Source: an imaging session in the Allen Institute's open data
# A motor cortex neuron that went quiet when its firing began to pay

While a mouse sat with nothing to do, one neuron in its motor cortex spent more time active, by a small margin, than any of the 24 cells watched alongside it. Then that neuron was put in control of a water spout, so that its firing could earn the mouse a drink. It promptly became one of the quietest cells in the group. Had it simply carried on as before, it would have won roughly 58% of the trials. It won 24%.

This session shows a circuit in which conditioning did not clearly take hold within twenty minutes, and it shows some of what the conditioning was up against. The chosen cell fired as part of an existing group, probably one tied to body movement. The start of a trial lifted it only a third of the way to the level that moved the spout. And more than half of the spout's movements, which were meant to tell the mouse what the cell was doing, came when the cell was doing almost nothing.

## The circuit and the task

The cells lay about 125 micrometres deep, in upper layer 2/3 of primary motor cortex, in a male mouse nearly five months old. They were excitatory neurons carrying GCaMP6s, a protein that brightens when firing lets calcium in. A two-photon microscope followed 25 hand-picked cells at 19 frames a second, through 3.9 minutes of rest and then 19.6 minutes of task. The mouse was head-fixed in a tube and could not run.

One cell, the conditioned neuron, drove the spout. Each of 82 trials began with the spout withdrawing and a tone sounding. Whenever the cell's brightness passed a threshold, the spout stepped about 0.7 mm closer, and brighter signals made it step faster. Nine steps within ten seconds made water available. The next trial waited until the cell was quiet. The pause also held a slot of about two seconds for light stimulation, but no stray light shows in the recording, and it is not known whether any was given.

Mice usually learn this in minutes. In the published account of the task (Daie and colleagues, 2026, a preprint), success rose by an average of 23% by the fortieth trial. The conditioned neuron roughly doubled its activity while most of its neighbours changed little.

This mouse's earlier training is not recorded here, but it behaved as if it knew the apparatus. It collected all 20 rewards within 0.2 seconds of their becoming available. It also licked on four trials in which the spout stopped one step short.

Below, activity is given as a percentage above a cell's own baseline brightness. A cell is called active when its brightness has at least doubled. A burst is an episode of such activity, with closely spaced peaks counted together.

## The conditioned neuron fell quiet at once

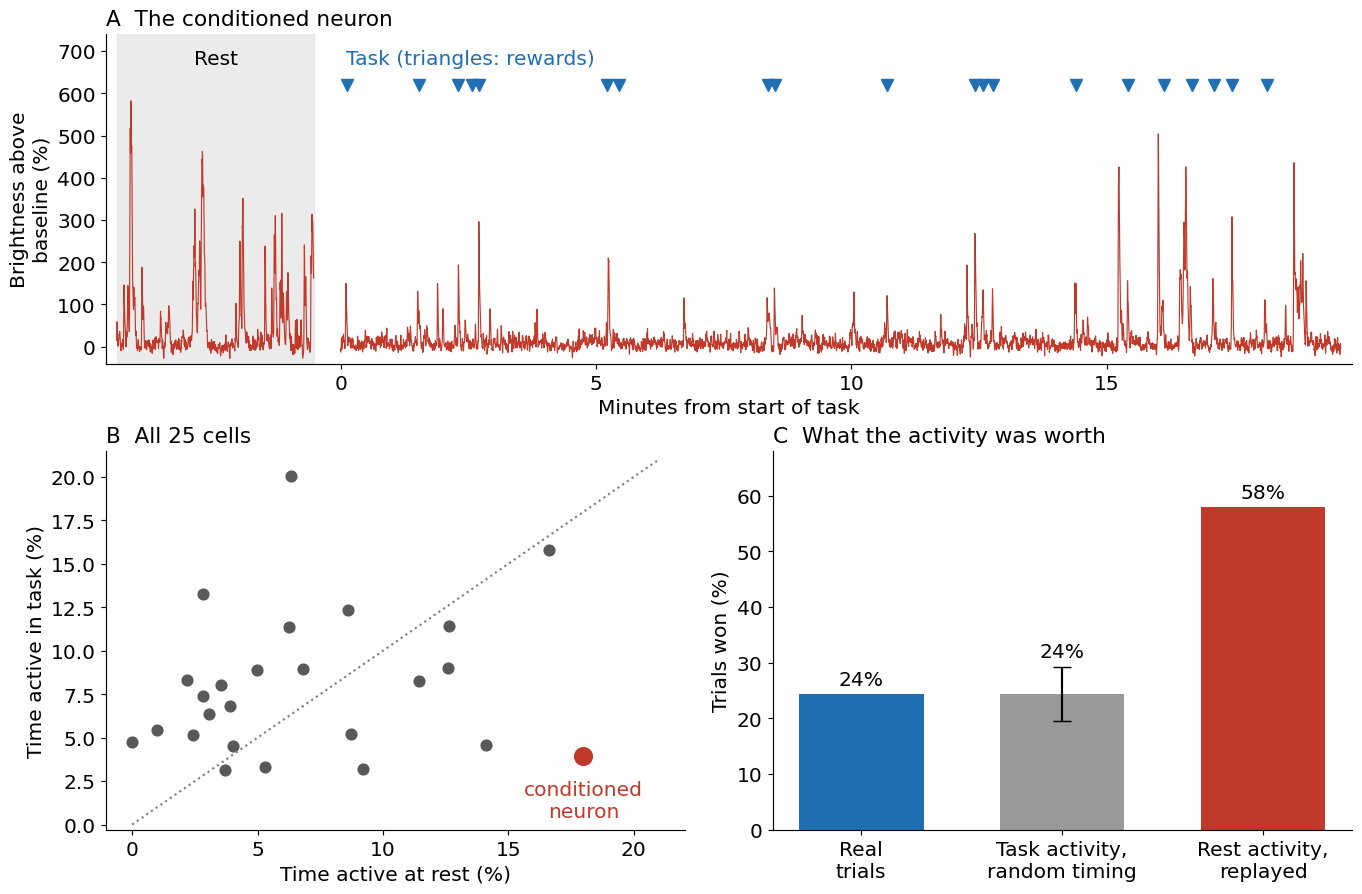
The conditioned neuron was active 18% of the time at rest and 3.9% of the time in the task. Its bursts fell from 3.1 to 1.2 a minute, and their median height fell from about 275% to 155%. The change was there from the outset. Its mean activity was 64% in the last minute of rest and 12% in the first minute of the task, which began half a minute later. Its best four minutes of the task, near the end, reached about 70% of the resting level.

Most of the sample did not follow. Fifteen of the other 24 cells increased their mean activity, and the median time active rose from 5.1% to 7.7%. The conditioned neuron kept a third of its mean resting activity, the steepest fall of any cell.

The cost can be estimated, because a simple model of the spout, fed the cell's brightness, reproduces the outcome of 80 of the 82 trials. Fed the resting activity, the same model wins 58% of trials. That figure rests on only twelve resting bursts, and anything from about 35 to 85% is plausible, but even the low end beats the real score.

Fading of the indicator cannot explain so abrupt a fall in a cell that later produced bursts of 500%. A more serious worry is that a cell picked for being lively will tend to look duller afterwards. However, this one had already been assigned to the spout 90 seconds before the rest period ended, and it was active for 22% of those 90 seconds. Cells also have lively and quiet spells of their own, and one other fell just as far within the task. Only the timing points to the task as the cause.

My guess is that the cell takes part in some movement that an idle mouse makes often and a mouse watching for a spout holds back. It would have to be a particular movement, because small jolts of the brain, a sign of body movement, were no rarer in the task than at rest. Experimenters in this task deliberately choose cells that are active but respond weakly to the start of a trial. That choice may sometimes land on a cell that the task itself discourages.

## Bursts won the water, but noise made most of the steps

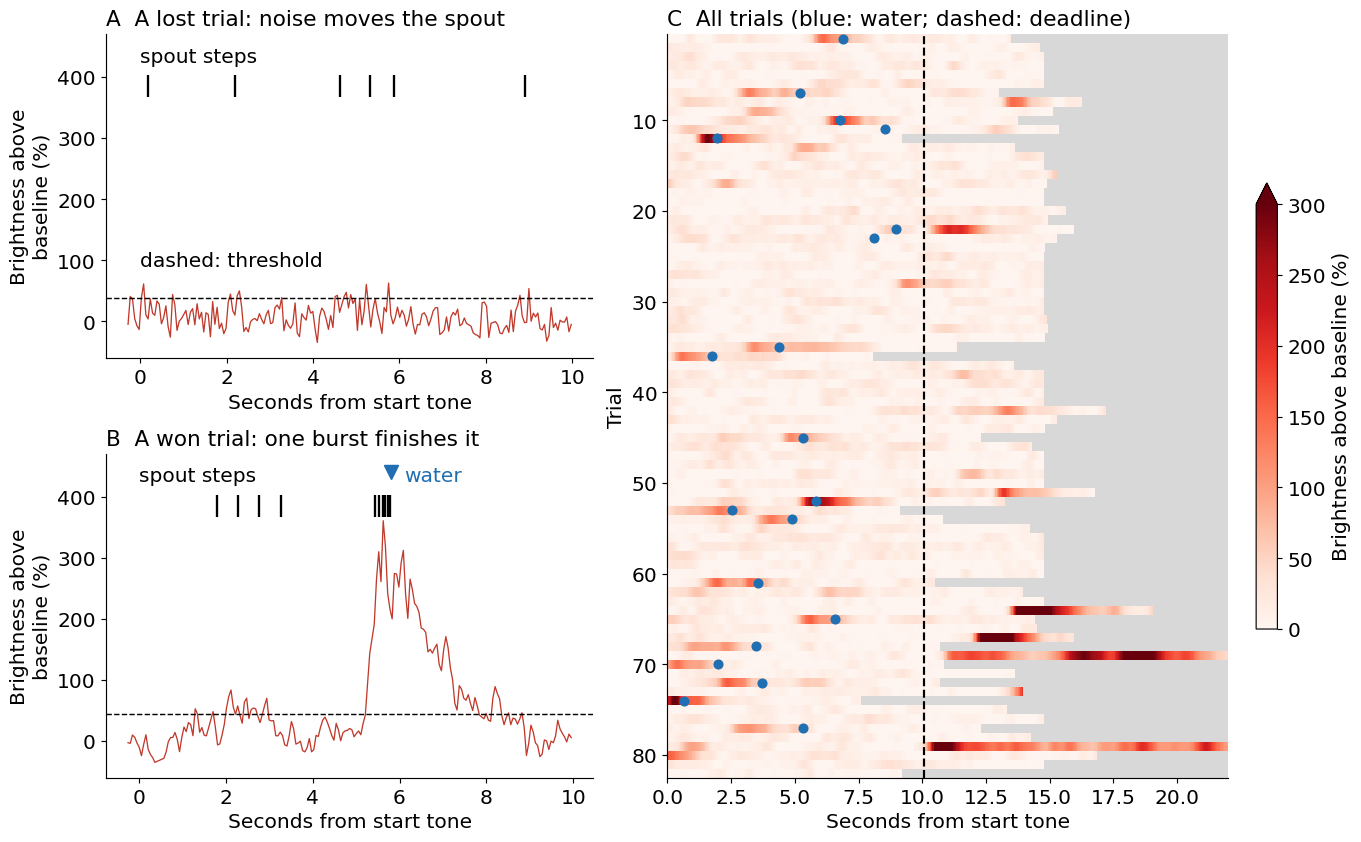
Success was close to all or nothing. The conditioned neuron doubled its brightness before the end of 17 of the 20 won trials, but in only 2 of the 62 lost ones. A winning burst usually peaked within the last second and a half before the spout arrived, pushing it through the remaining steps in a rush.

Yet the spout moved on nearly every trial, by a median of four steps even on lost ones. The threshold usually lay only about 45 to 55% above baseline, while the cell's measured brightness flickered by about 18% from frame to frame. Now and then a single frame crossed the line. Of 437 steps, 244 (56%) occurred while the cell's activity in the surrounding second averaged below 30%. On lost trials the share was 83%.

Quiet frames put in random order still gave the model about three steps a trial, so no organised firing is needed to produce them. The probable source is the randomness of counting few photons, although isolated spikes may be hidden in it. Three rewards arrived without a preceding burst, two of them just after the threshold had been lowered.

The mouse therefore received two kinds of feedback. A rapid run of steps usually meant that the cell had fired. A lone step usually meant little. Lone steps may have kept the mouse interested, but they could also have encouraged whatever it happened to be doing, including keeping still.

## Large bursts came back, but after the deadline

The mouse won 9 of the first 41 trials and 11 of the last 41, a difference well within chance. Nor did the cell concentrate its firing where it counted. Sliding the whole schedule of trials to random positions along its activity gives an average of 20 wins (95% range 16 to 24), the same as the real number.

In the last quarter of the session the cell's mean activity during trials rose only from 13% to 15%. Between trials it rose from 15% to 49%, but that rise came entirely from four episodes. In the other 15 late pauses the cell averaged 9%, as quiet as ever. The four episodes held its largest bursts of the task, 430 to 500% high, and all peaked after a lost trial had timed out. Because the next trial waited for the cell to settle, they stretched the usual pause of 4.7 seconds to between 6 and 15 seconds.

Some evidence does point to a little learning. Wins came sooner, at a median of 6.0 seconds for the first ten and 3.5 seconds for the last ten. That trend is no longer reliable once the three slow wins without bursts are set aside. The task also grew harder, since the cell's baseline dimmed by 14% and the threshold did not keep pace. At constant difficulty the model gives 7 wins in the first half and 12 in the second, which is suggestive but still within chance.

Reward may have begun to make bursts more likely before the circuit could tie them to the tone. Equally, the mouse may have been fidgeting between trials, since three of the four bursts came with an unusual shift of the brain. Four late episodes cannot separate these readings.

## The winning burst belonged to an existing group

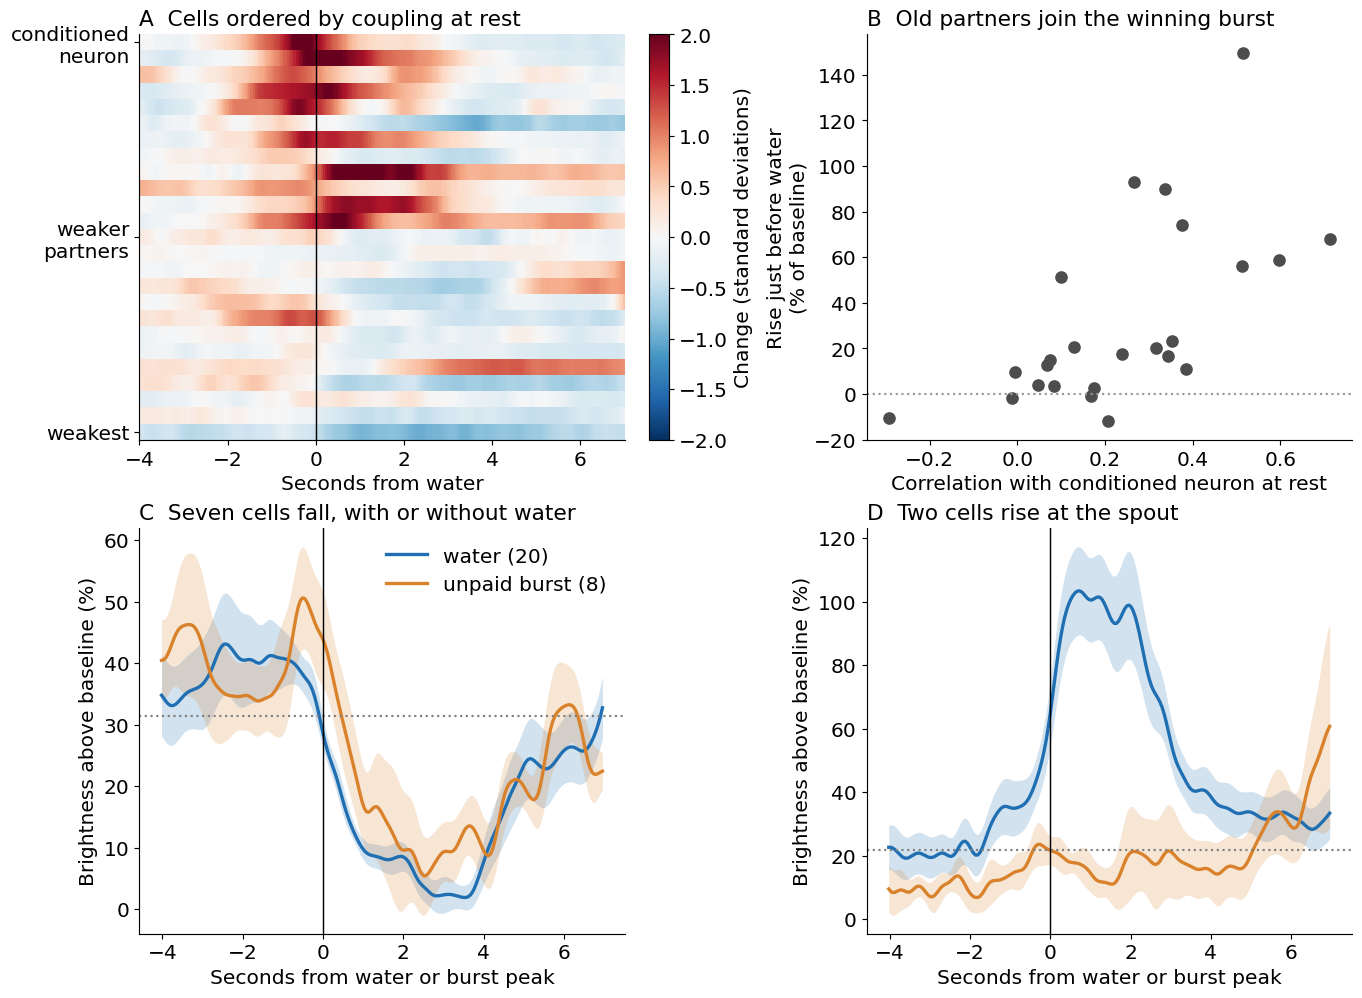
The conditioned neuron did not fire alone. Eight of the other 24 cells rose reliably in the second before water, by about 50 to 150% of baseline, although their activity had no direct effect on the spout. They also rose with bursts that earned nothing.

Which cells would join could be foreseen before the first trial. The more closely a cell had followed the conditioned neuron at rest, the more it rose before water (rank correlation 0.69; panels A and B). All four of its closest resting partners were among the eight. Across all 300 pairs of cells, the pattern of correlations at rest resembled that in the task (correlation 0.64, against at most 0.29 with cell identities shuffled). The resemblance survived removal of the signal common to all cells (0.56). No two cells shared appreciable frame-to-frame noise, so the partners are not one cell measured twice.

The group does not fully explain the conditioned neuron's silence, however. Its four closest partners lost only about a fifth of their mean activity in the task, while it lost two thirds. Weights learned at rest let the other cells predict the timing of its task activity (correlation 0.49), but they predicted about twice the amount it produced. Perhaps it lost an input of its own, or a modest fall in shared input left it disproportionately short of firing threshold.

The shared input probably accompanies movement. Small shifts of the brain, the only sign of body movement available here apart from licks, predicted about 30% of the variance in the conditioned neuron's signal, or about 15% without the last five minutes and their large bursts. Half of its bursts came with a jolt of more than about a micrometre, compared with 22% of random moments.

Such shifts can also create false signals, but that is an unlikely source for these bursts. The shifts were a few micrometres at most, whereas the bursts multiplied brightness up to sixfold and faded over about a second, as calcium signals do. Only 18 of 87 jolts came with a burst. Seven of the eight partners still rose before water once brain position was allowed for.

In monkeys, rapid learning of brain-computer interfaces largely preserves existing correlations between neurons (Sadtler and colleagues, 2014). Here too, reward was earned with a pattern that the circuit already had, although there was little learning to disturb it.

## A second group shut down, with or without water

Seven other cells fell quiet in the wake of the burst. They were intermittently active while the mouse waited, averaging 31% over the task. Between 1.5 and 4 seconds after water they fell to 5%. As a group they were below their average after all 20 rewards. Three recovered in about four seconds, while the others took seven to ten, remaining subdued as the next trial began.

This looks like a reward signal, but water was not needed. The conditioned neuron produced eight bursts far from any reward, and after these the group fell to 10% with much the same time course (panel C), with six of its seven cells taking part. Seven of the eight bursts were followed by the fall, and none of those seven involved a lick on the spout. The pause between trials was not the cause, since the group stayed at about 35% after trials that timed out without a burst. After bursts at rest the fall was smaller and not reliable.

The circuit therefore seems to switch between a waiting state and an acting state, with each group of cells favouring one. The bursting cells might silence the waiting cells through local inhibitory neurons, or a movement might withdraw the input that sustains them. No inhibitory cells were recorded, so both are guesses. There is a precedent in whisker motor cortex, where about half of layer 2/3 neurons reduce their firing as whisking starts (Sreenivasan and colleagues, 2016).

Two other cells, picked out as the clearest cases, did distinguish paid from unpaid bursts (panel D). They averaged 97% just after water and 16% after unpaid bursts. One of them also responded strongly on two of the four trials with dry licks, which hints at licking more than reward. Neither was dependable. One answered each of the first five rewards strongly but only three of the remaining fifteen, while the other responded mainly to the later ones.

## The cortex registered even accidental steps

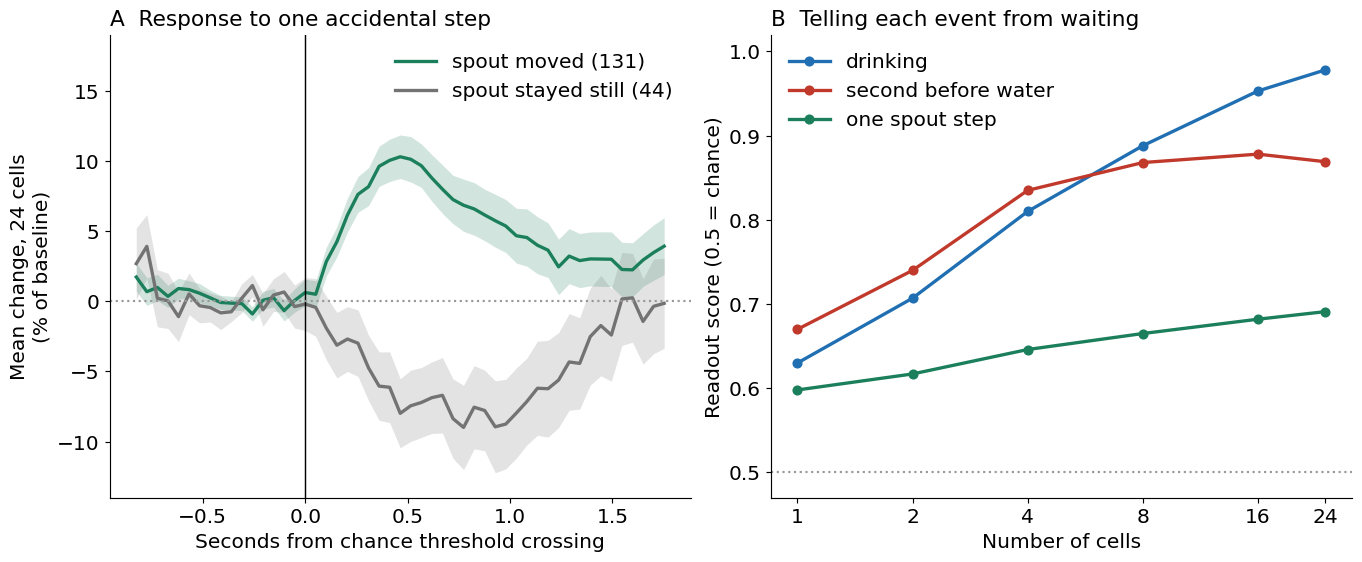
The noisy threshold supplied a natural experiment. On 131 occasions the spout took a lone step, well away from the tone and from reward, while the conditioned neuron stayed quiet. The other cells' average began to rise about 0.1 seconds later and peaked at 10% after roughly half a second. Roughly half of the 24 responded reliably, by about 6 to 20% each.

On 44 similar threshold crossings that did not move the spout, there was no rise. The average dipped instead, perhaps because chance crossings tend to occur at the top of small shared fluctuations. The response therefore followed the spout and not the crossing.

The response cut across the two groups. Five of the seven cells that shut down after bursts answered a step, but so did several of the conditioned neuron's partners. When isolated steps are counted whether or not a burst followed, 19 of the 24 cells rose, the eight partners by 13% on average and the rest by 10%.

Sound, vibration or whisker contact from the spout probably reached motor cortex through its sensory inputs. Part of the response may reflect the mouse's own reaction, since it tended to be larger when a brain shift followed the step, although it persisted without one. Part may be glow from surrounding axons and dendrites, and only five or six cells stood out above the signal common to all.

The start of a trial was noticed too. Sixteen of the 25 cells rose, including four of the eight partners, and a brain jolt followed 40% of starts, compared with 6% of the periods just before. The conditioned neuron rose by about 15%, typical of the sample but only a third of the way to threshold. So the cue and the feedback both reached this patch of cortex, but they seldom set off the burst that would have paid.

## Sparse events, readable from a few cells

During the task the median cell produced 3.1 large calcium peaks a minute, with a range across cells of 0.5 to 5.7. A typical peak stood 175% above baseline and fell by half in 0.9 seconds, a time that largely reflects the slow indicator. The most active tenth of a typical cell's time held 53% of its signal. On average only two of the 25 cells were active at once. Six or more were active together 5.2% of the time, against 1.1% if the cells had been independent. Because these cells were hand-picked, the wider population is probably quieter.

This coordination made the large events easy to read without the conditioned neuron. The score in panel B of the last figure is the chance of correctly telling an event from a moment of waiting, in stretches of the session not used to fit the readout.

For the second before water, a typical single cell scored 0.67, four random cells about 0.83 and eight 0.87. The score stalled there because of the three rewards that arrived without a burst. For the 17 real winning bursts it kept climbing, to 0.97 with all 24 cells. For drinking it rose from 0.63 with one cell to 0.89 with eight and 0.98 with all 24, partly by reading the wake that any burst left behind. Rising and falling cells probably cover for one another's lapses. A lone spout step reached only 0.69 with all 24 cells.

## What this session suggests

In this one mouse, a neuron's liveliness at rest was a poor guide to how available it would be in the task. Its bursts kept their old partners, were followed by the silence of a second group, and were no better timed than chance would give. Twenty rewards, mixed with a great deal of misleading feedback, changed that little.

Daie and colleagues propose that successful learning reroutes activity present before a trial starts towards cells that fire later and drive the conditioned neuron. Here the cue and the spout already reached the group that could win the water, but they raised it by only 10 to 20%, far short of a burst. My guess is that learning would have had to strengthen some such early drive until it could set the group off. Video of the mouse, and the same cells on another day, would be needed to test it.

